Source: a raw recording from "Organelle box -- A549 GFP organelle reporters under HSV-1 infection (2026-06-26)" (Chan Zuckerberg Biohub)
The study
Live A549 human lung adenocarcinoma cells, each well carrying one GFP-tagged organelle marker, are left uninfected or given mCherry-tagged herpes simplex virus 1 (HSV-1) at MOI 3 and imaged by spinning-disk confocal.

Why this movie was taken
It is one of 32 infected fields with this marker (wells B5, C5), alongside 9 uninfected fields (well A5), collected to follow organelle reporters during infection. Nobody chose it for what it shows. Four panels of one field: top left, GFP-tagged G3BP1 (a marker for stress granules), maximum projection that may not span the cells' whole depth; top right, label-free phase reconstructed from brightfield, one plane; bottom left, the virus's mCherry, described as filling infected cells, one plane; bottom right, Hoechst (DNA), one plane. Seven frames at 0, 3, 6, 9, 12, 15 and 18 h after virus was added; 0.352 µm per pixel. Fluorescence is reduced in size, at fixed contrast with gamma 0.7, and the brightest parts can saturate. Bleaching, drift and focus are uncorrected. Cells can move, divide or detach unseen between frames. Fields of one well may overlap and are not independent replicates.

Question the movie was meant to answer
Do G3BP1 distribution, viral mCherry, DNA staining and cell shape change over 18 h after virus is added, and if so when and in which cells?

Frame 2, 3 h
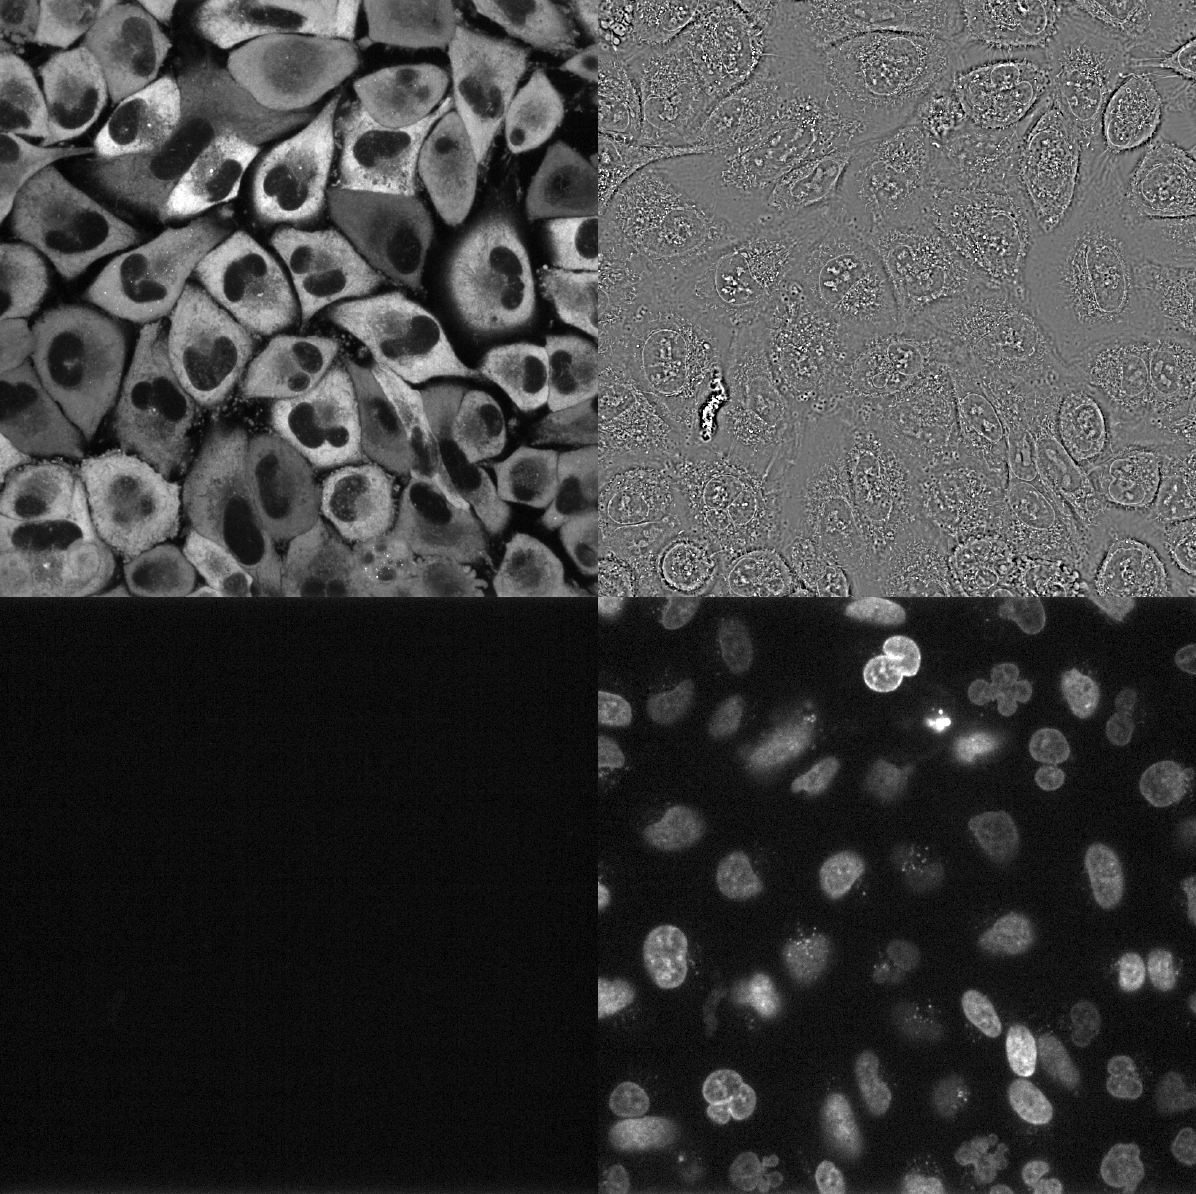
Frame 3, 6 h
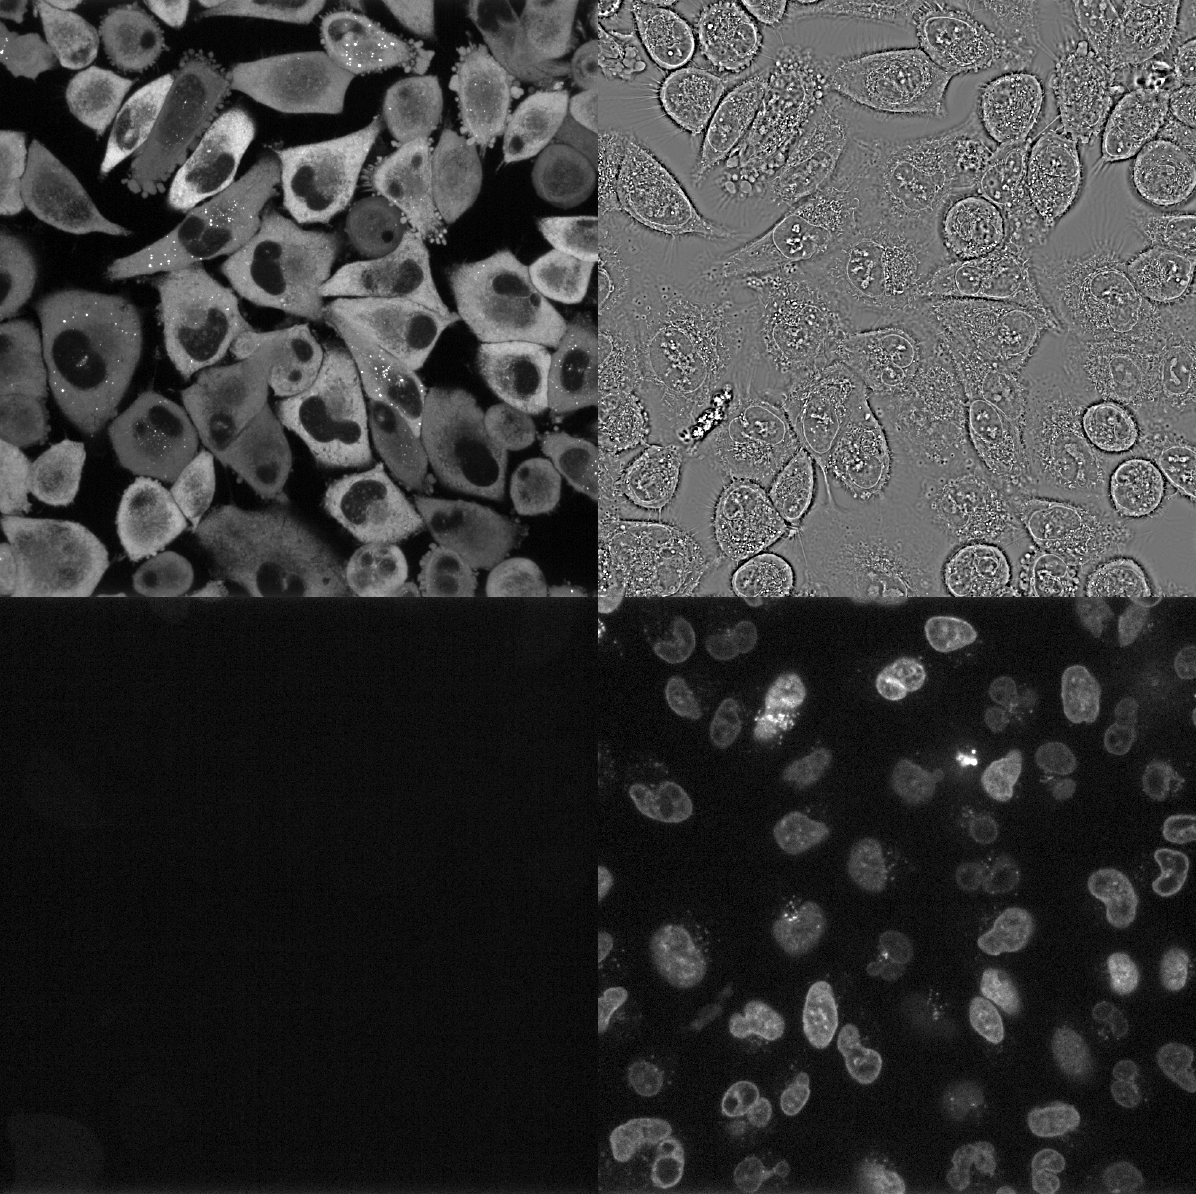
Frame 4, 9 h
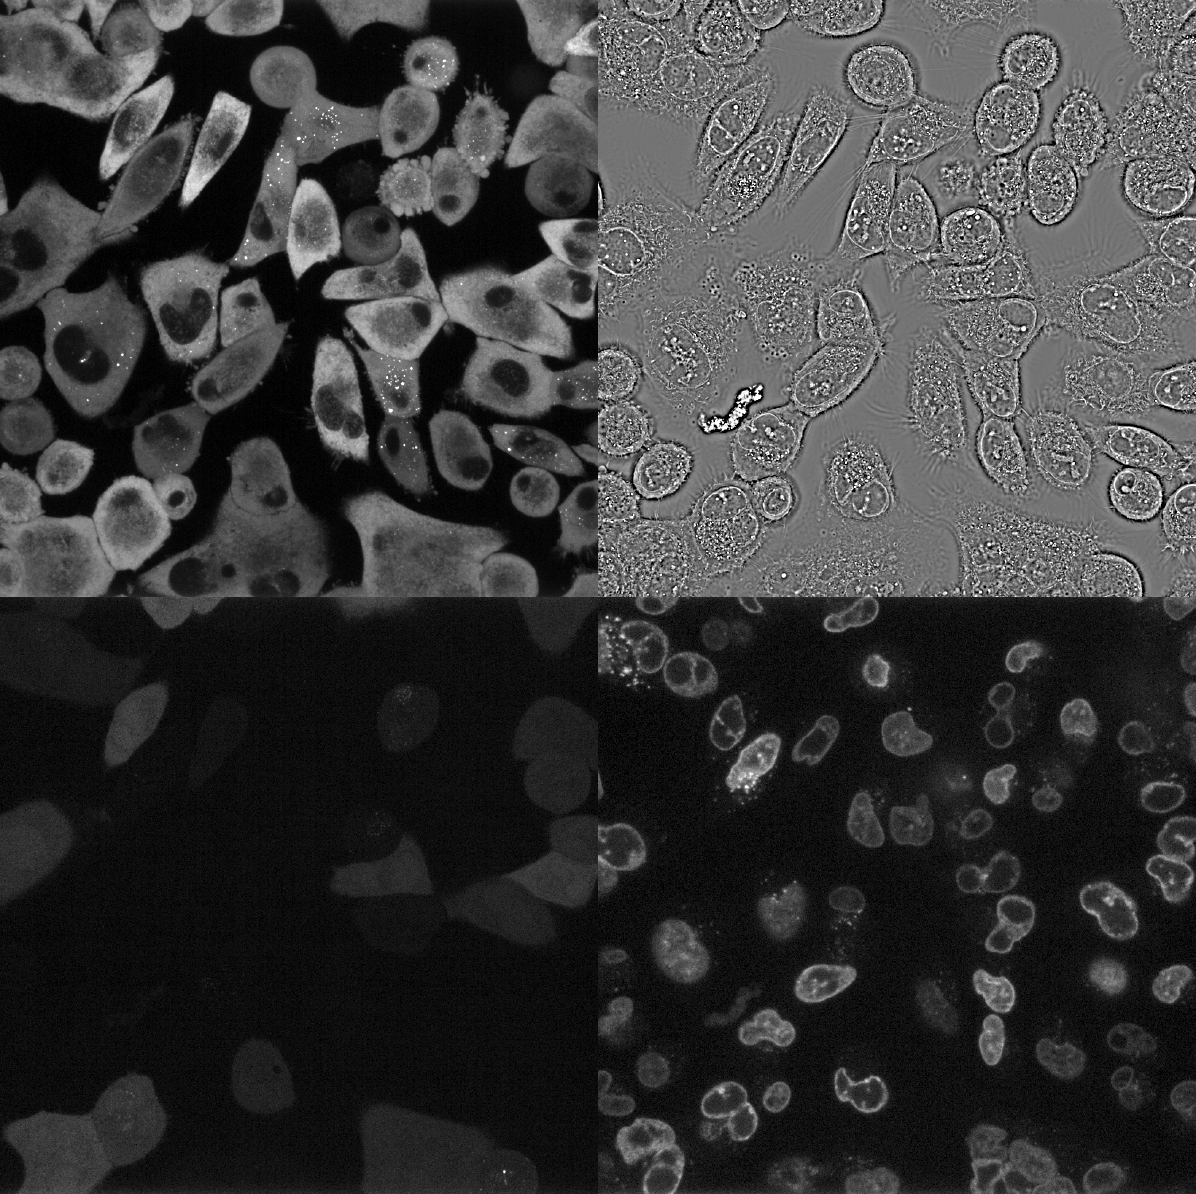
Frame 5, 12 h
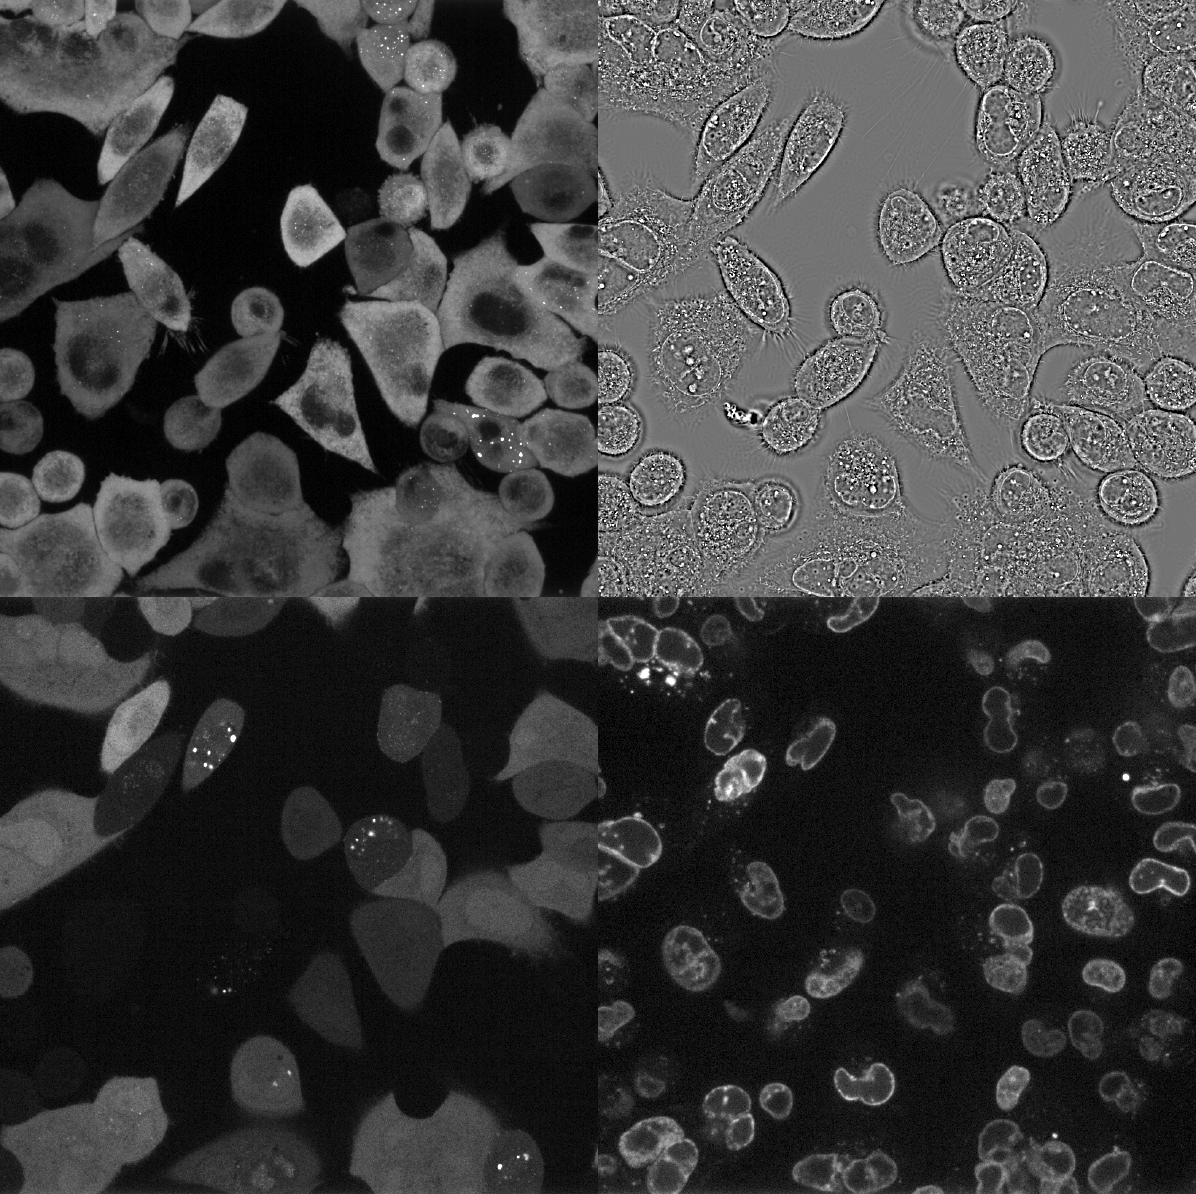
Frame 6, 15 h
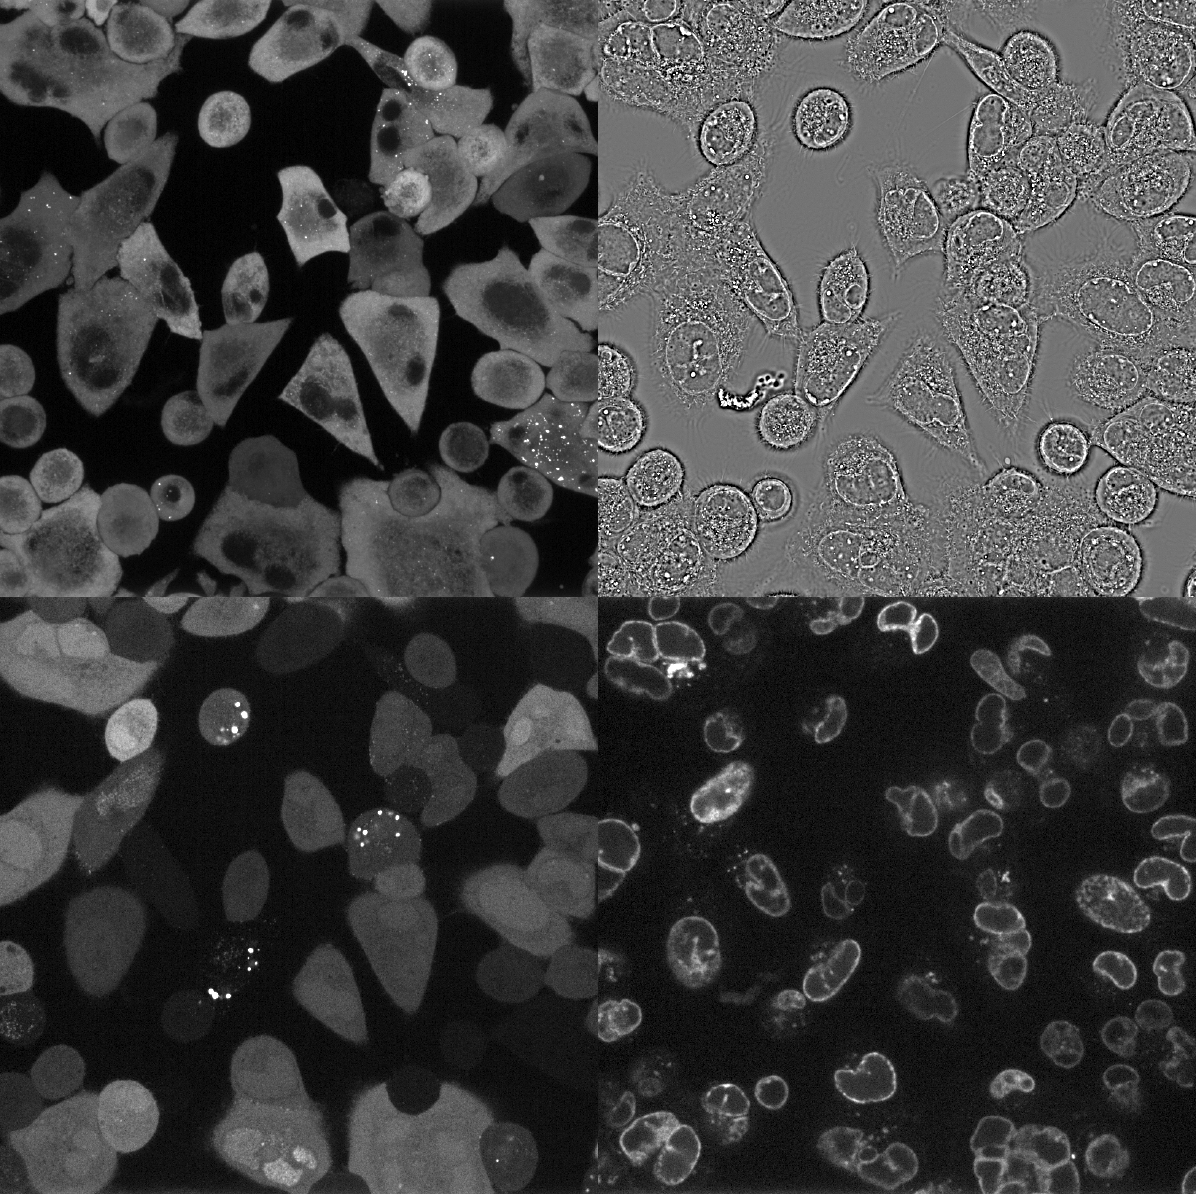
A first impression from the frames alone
One trackable cell forms G3BP1 foci, clears them, then turns on viral mCherry. Seen: foci at 6 and 9 h, mostly gone by 12 h with marginal mCherry, clear mCherry at 15 h with only fine specks. Known: stalled initiation condenses G3BP1, and viral proteins can reverse the block. Inference: a temporary antiviral arrest may delay viral expression and be overcome before the reporter rises. This would explain why early granule-bearing cells lack mCherry without their being uninfected. It rests on one confidently followed cell, so coincidence is possible.

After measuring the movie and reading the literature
Granules often fade as virus marker rises
In 8 of 14 followed herpes-infected lung cells with bright spots of a stress-granule protein, the spots faded and the virus's red marker then came on (6 cells) or came on within the same three hours (2 cells); the other 6 did not fit this pattern, and nothing here shows that the spots delay the virus.

Tests that came out against or could not be run come first. Foci retention did not rank significantly with final mCherry over 14 tracks (p=0.20). A delay test leaned the expected way at 12 h, depended on settings (p=0.005-0.24) and was never significant at 15 h. No perturbation, translation readout, second granule marker or finer sampling exists here. Cause is therefore untested.

What is seen: in the reader's cell, G3BP1 foci rise from none at 3 h to 18 and 15 at 6 and 9 h; summed contrast falls from 96 to 13 by 12 h with cytoplasmic GFP unchanged. mCherry is at background to 9 h, marginal at 12 h (16) and clear at 15 h (44). Clearance is incomplete and contrast partly returns at 18 h. The loss coincides with nuclear enlargement and Hoechst reorganisation, so infection was already under way.

The event recurs. Of 14 hand-tracked foci-bearing cells in four infected movies, eight lost most foci and became mCherry-positive: six with loss a frame earlier, two with both in one interval. Six did not: three kept foci to 15 h and stayed dark (one of these lost most by 18 h, still dark), one kept growing foci with faint mCherry, one turned on with most foci left, and one gained foci after mCherry. Two uninfected movies have essentially no foci. At 9 h foci-bearing cells were less often mCherry-positive when pooled (5/32 vs 57/127), but not in the main movie (2/5 vs 11/27), and not pooled at 12 or 18 h. The order is a tendency.

Could processing make it? The GFP view is a maximum projection that may miss depth, sampled every 3 h. Rounding could hide foci in M4, R2 and R3; it is unlikely in the focal cell, which stays flat, and in P3 and R1, which respread with few foci. The apparent nuclear GFP gain may be a projection effect.

Alternatives remain: nearly all cells eventually turn on, so early foci tend to precede mCherry; foci may mark slower infection; they may be RNase L-dependent bodies, which A549 cells make (PMC7008361); nuclear recruitment of G3BP1 may disperse them (PMC11998503).

No paper accompanies the dataset. The nearest opened paper shows transient granules before viral mCherry in Sindbis virus, some granule cells never turning on (PMC6548403). A review says wild-type HSV-1 does not accumulate granules (PMC4810271). What is left as new is that kind of sequence in some HSV-1-infected A549 cells. Imaging every 10-15 min with a second marker and PKR or RNase L knockouts would test it.

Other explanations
1. Order without cause (about 45%, overlaps the main view): by 15 h 122/126 foci-poor and 23/29 foci-bearing cells are mCherry-positive, so any transient event at 6-9 h tends to precede mCherry. Against: three tracked cells with persistent foci stay at 15-16 at 15 h. 2. Foci mark slow infection rather than causing it: not excluded. Delay test, cells mCherry-negative at 9 h: 12 h medians 14-16 (foci-bearing, n=4-12) vs 18-23 (foci-poor, n=23-40), p=0.005-0.24 over 12 settings; with the strict negative cutoff it is significant only at the loosest link radius; at 15 h n=2-7 vs 17-28, p=0.26-0.66, never significant. 3. Focus, rounding or projection depth hides foci (about 10% for the focal cell, higher for tracks that round). M1 stays flat; P3 and R1 round at the loss but respread with few foci; M4, R2, R3 stay round. 4. Foci are RNase L-dependent bodies or another G3BP1 condensate (about 35%, an identity question): small and round, and wild-type A549 cells form such bodies after poly(I:C) (PMC7008361). No second marker. 5. G3BP1 moves into the nucleus and so disperses foci (about 15%; PMC11998503): nuclear GFP rises then, but projection confounds it. 6. Imaging or overexpression stress alone (under 5%): absent in two control movies, though these are a different well.

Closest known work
Nearest: PMC6548403 (opened passages). Live single-cell imaging in Sindbis virus with GFP-TIA-1 or GFP-ZAP and nsP3-mCherry: granules are transient (1-2 h), precede mCherry by 2-4 h, some granule cells never turn on, mock cells have none. Differs: RNA virus, U2OS cells for GFP-TIA-1, finer time steps. Left as new: the same kind of sequence in some HSV-1-infected A549 cells. PMC10695362 (opened passages): G3BP1-GFP A549 cells, Sendai virus; granules form and dissolve asynchronously and correlate with reduced viral protein, but the reporter came before granules and then fell. PMC4810271 (opened passages): review; WT HSV-1 (F, KOS) and HSV-2 do not accumulate stress granules, vhs-defective HSV-1 does late; vhs, ICP34.5, gB and Us11 oppose eIF2 kinases. No live single-cell order in the passages read. PMC11998503 (opened passages): PRV IE180 and HSV-1 ICP0/ICP4 colocalise with G3BP1 in nuclei; granules suppressed; fixed cells. PMC7008361 (opened passages): small G3BP1 RNase L bodies in A549 after poly(I:C). PMC6570482 (opened passages): HSV-1 single-cell timing variability and rare abortive antiviral cells; granules not mentioned in passages returned. PMC6821131 (opened passages): vhs-null virus triggers PKR and granules in restrictive cells. PMC9327678 (opened passages): no PABPC1 cytoplasmic foci with vhs-GFP HSV-1.

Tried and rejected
Dimming, saturation or display contrast as cause of the focal cell's foci loss: rejected. Foci as ordinary behaviour of the reporter line: rejected in two control movies. mCherry at foci vs at all cell pixels: lower at 9-12 h in all four infected fields except C5_10 at 12 h; about equal or lower later. Rank correlation over 14 tracks: not significant. Automatic links for a delay test: few and fragile. Limits: segmentation is rough, foci-bearing segments are larger and sometimes merged (main movie 9 h: 18703 vs 2972 px), so they have more chance to hold >=4 foci, and the mCherry cutoff of 18 is passed by 3 segmented cells in uninfected A5_6 (2/33 and 1/17). Tracks were picked by eye; disk masks can include neighbours' or nuclear spots; links for P4, Q5 and M5 are less certain. P2 (foci persist, dark) was left out because its last link is ambiguous. Not done: blinded or exhaustive tracking; well-level statistics (two infected wells, one control well).

